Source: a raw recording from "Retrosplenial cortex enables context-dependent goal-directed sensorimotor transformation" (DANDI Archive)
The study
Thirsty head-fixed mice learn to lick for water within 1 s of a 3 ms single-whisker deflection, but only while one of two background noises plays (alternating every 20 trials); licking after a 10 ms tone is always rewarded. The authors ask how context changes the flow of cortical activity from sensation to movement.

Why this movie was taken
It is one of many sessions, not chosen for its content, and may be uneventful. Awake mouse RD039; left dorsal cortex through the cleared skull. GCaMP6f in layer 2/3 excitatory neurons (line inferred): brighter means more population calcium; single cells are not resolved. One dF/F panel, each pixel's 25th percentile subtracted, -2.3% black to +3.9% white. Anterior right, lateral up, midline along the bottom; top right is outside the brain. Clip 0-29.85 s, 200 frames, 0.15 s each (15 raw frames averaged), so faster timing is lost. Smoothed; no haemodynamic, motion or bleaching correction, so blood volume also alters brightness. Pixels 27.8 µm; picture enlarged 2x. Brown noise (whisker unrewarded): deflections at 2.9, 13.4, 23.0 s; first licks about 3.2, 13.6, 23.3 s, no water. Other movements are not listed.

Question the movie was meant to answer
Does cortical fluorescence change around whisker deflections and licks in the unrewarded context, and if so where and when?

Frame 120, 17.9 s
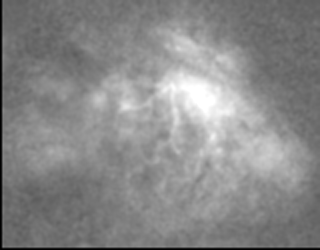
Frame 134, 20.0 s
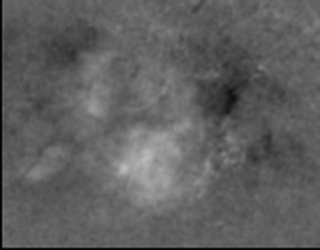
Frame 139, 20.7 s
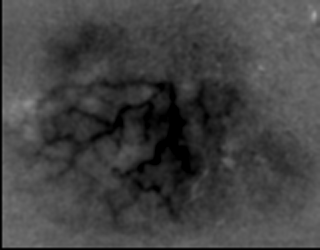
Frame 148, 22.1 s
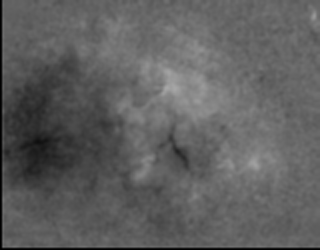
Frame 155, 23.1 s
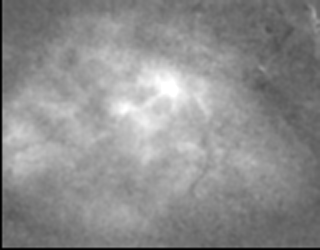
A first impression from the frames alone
Dilation may begin in a medial branch, travel along the tree and clear there last. Frames: at 20.4 s the medial fork inside the active medial focus is already dark while the lateral-posterior limb of the same tree is still partly bright. By 20.7 s the whole tree is dark, including parts beside weakly active tissue. By 22.1 s only a medial branch stays dark while the lateral limb is bright again. Established: arterial dilation can be conducted upstream along the vessel wall. Inference: one branch both starts and ends the response, so the medial firing at 19.5-20.3 s may have triggered it. One event, uncorrected single-wavelength light and body movement limit confidence.

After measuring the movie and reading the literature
Brain artery darkens nearly together, not from one branch
A branching surface vessel in an awake mouse's cortex darkens about a second after a burst of brain activity; the inner branch does not clearly start it, as first read, because the whole tree darkens within about a third of a second, and only the late clearing of one inner branch holds up.

First, what is missing: ordering branches of a dilating artery needs raw 100 Hz frames and a haemoglobin or diameter measure. Neither is available; "dilation", "artery" and "upstream" are inferences. Seen is only light lost along a branching line. Blood absorbs excitation and emission, so this is what a widening surface vessel would do.

The tree is real. It darkens at 20.25-20.55 s, about a second after a broad burst, and is mostly gone by 22.2 s. Its profiles are symmetric troughs rather than displacement pairs, although movement is present at onset. The same tree darkens at 4 s and partly at 10 s; trees are visible in 3 of 5 other movies.

The claimed beginning is not supported. At 20 s the trunk passes threshold at 20.17 s, medial-posterior at 20.24 and medial-anterior at 20.40. Over many settings the trunk leads medial-anterior 45/45 and medial-posterior 41/45, the latter by only half a frame. The dark medial twigs seen at 20.4 s are real, but the trunk and a lateral branch are dark then too, and the twigs, still about 1% above baseline, may partly be vessels that did not brighten with the tissue.

Nor do I claim the reverse. Across the movie's four dips, threshold timing puts the trunk before both medial branches in 3 of 4, but half-fall timing puts medial-posterior first in 3 of 4, and at 24 s medial-anterior leads. In RD043, contrast leans medial by a frame while absolute brightness is lateral first. Order depends on event and measure; near-synchrony at 0.15 s is the safe statement.

The claimed ending holds at 20 s: medial-anterior stays dark to 22.65 s, lateral branches to 21.3-21.45 s. It clears last in 2 of 4 events. It was also longest at the display floor, and lateral calcium was returning, so late clearing does not show where the response began.

Processing matters. Averaging 15 frames hides lags below 0.15 s and could make a fast wave look synchronous. Percentile subtraction shifts each pixel's zero, affecting absolute crossings. Clipping hides the trough, and absent haemodynamic correction is why vessels show at all. The 30 s excerpt gives four dips.

Nearest known work is PMC8270975, variable overlapping onsets along cortical arbours; PMC7481125 measured retrograde delay, and PMC12119086 darkening with vessel dilation. Nothing firm is left as new. The source passages I read do not discuss vessels. The value is a caution: dips of about 2% or more here look vascular, so uncorrected single-wavelength dF/F should not be read as falls in neural activity.

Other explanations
1. Dilation starts in a medial branch and is conducted upstream (reader): about 7%. For: medial patch active 19.5-20.3 s; medial branch clears last; medial-first by half-fall for medial-posterior in 3 of 4 events, none being the 20 s event; RD043 contrast lean. Against: at 20 s trunk level or first on all three measures. Trunk and medial-anterior midpoints lie about 26 px apart, 0.7 or 1.4 mm depending on whether 27.8 micrometres is the unenlarged or enlarged pixel; at the published 1.15-1.6 mm/s the medial branch should lead by about 0.45-1.25 s, but it lags by about 0.2 s. Faster conduction could hide inside a frame and is not excluded.
2. Vessels failing to brighten with active tissue, so looking dark without dilating: about 35% as contributor to the medial darkness at 20.4 s, under 5% for the whole event. For: medial fork still about +1% absolute inside a bright patch at 20.4 s. Against as whole: vessels fall below -2%; in bright frames vessel contrast normally rises with flank brightness (slope +0.06 to +0.13).
3. Brain displacement: under 10% as main cause, but could disturb onset order. For: movement texture in frames 129-137, pale/dark ridge at frame 136. Against: symmetric troughs.
4. Late medial clearing reflects trough depth, clipping and returning lateral calcium signal, not origin: about 70%. For: medial-anterior longest at the floor; lateral tissue brightens at 22.05 s. Against: flank-corrected contrast stays low, and medial-anterior also clears last at 24 s (25.05 vs trunk 24.15 s) without long clipping. It clears last in 2 of 4 events: tied with trunk at 4 s, never below -0.3% at 10 s.

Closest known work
Nearest: PMC8270975 (passages opened): onset order along cortical arbours is variable and overlapping without statistical difference, the pial vessel sometimes as fast as the penetrating arteriole. Same: near-synchronous, variable order. Differs: two-photon diameters, whisker stimulus. Left as new here: nothing firm; a single-wavelength example only.
PMC7481125 (opened): retrograde pial dilation in awake mice, 1.15 mm/s (delay between maxima, OCT) and ~1.6 mm/s (total haemoglobin), peak 1.3-2 s. Same: about a second after activity. Differs: retrograde delay measured; none seen here.
PMC12119086 (opened): vessel area explains over 80% of GFP variance in example data, and widefield shows similar magnitudes. Same cause of darkening; no branch timing.
PMC8343016 (opened): GCaMP6f with haemoglobin imaging in seizures; related only.
PMC6286957, PMC7935492, PMC7556878 (abstracts only): vascular gap junctions, endothelial conduction, nNOS neurons and arterial dilation.

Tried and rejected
Half-fall timing in ~10-pixel pieces was noisy and depends on pre-event contrast; half-fall and threshold timing disagree, and both are reported. Contrast at 20.7-21.5 s is unusable because vessel and flank clip. The first ridge detector failed on a library argument, rerun; its ranking also picks movement and bright vessels, so tree counts are by eye. Not possible: raw 100 Hz timing, registration to the raw vessel image, artery/vein identity, diameter. An earlier draft gave clip counts of 8-12 frames for medial-anterior; those were over the whole movie, and the event-only count is 6.

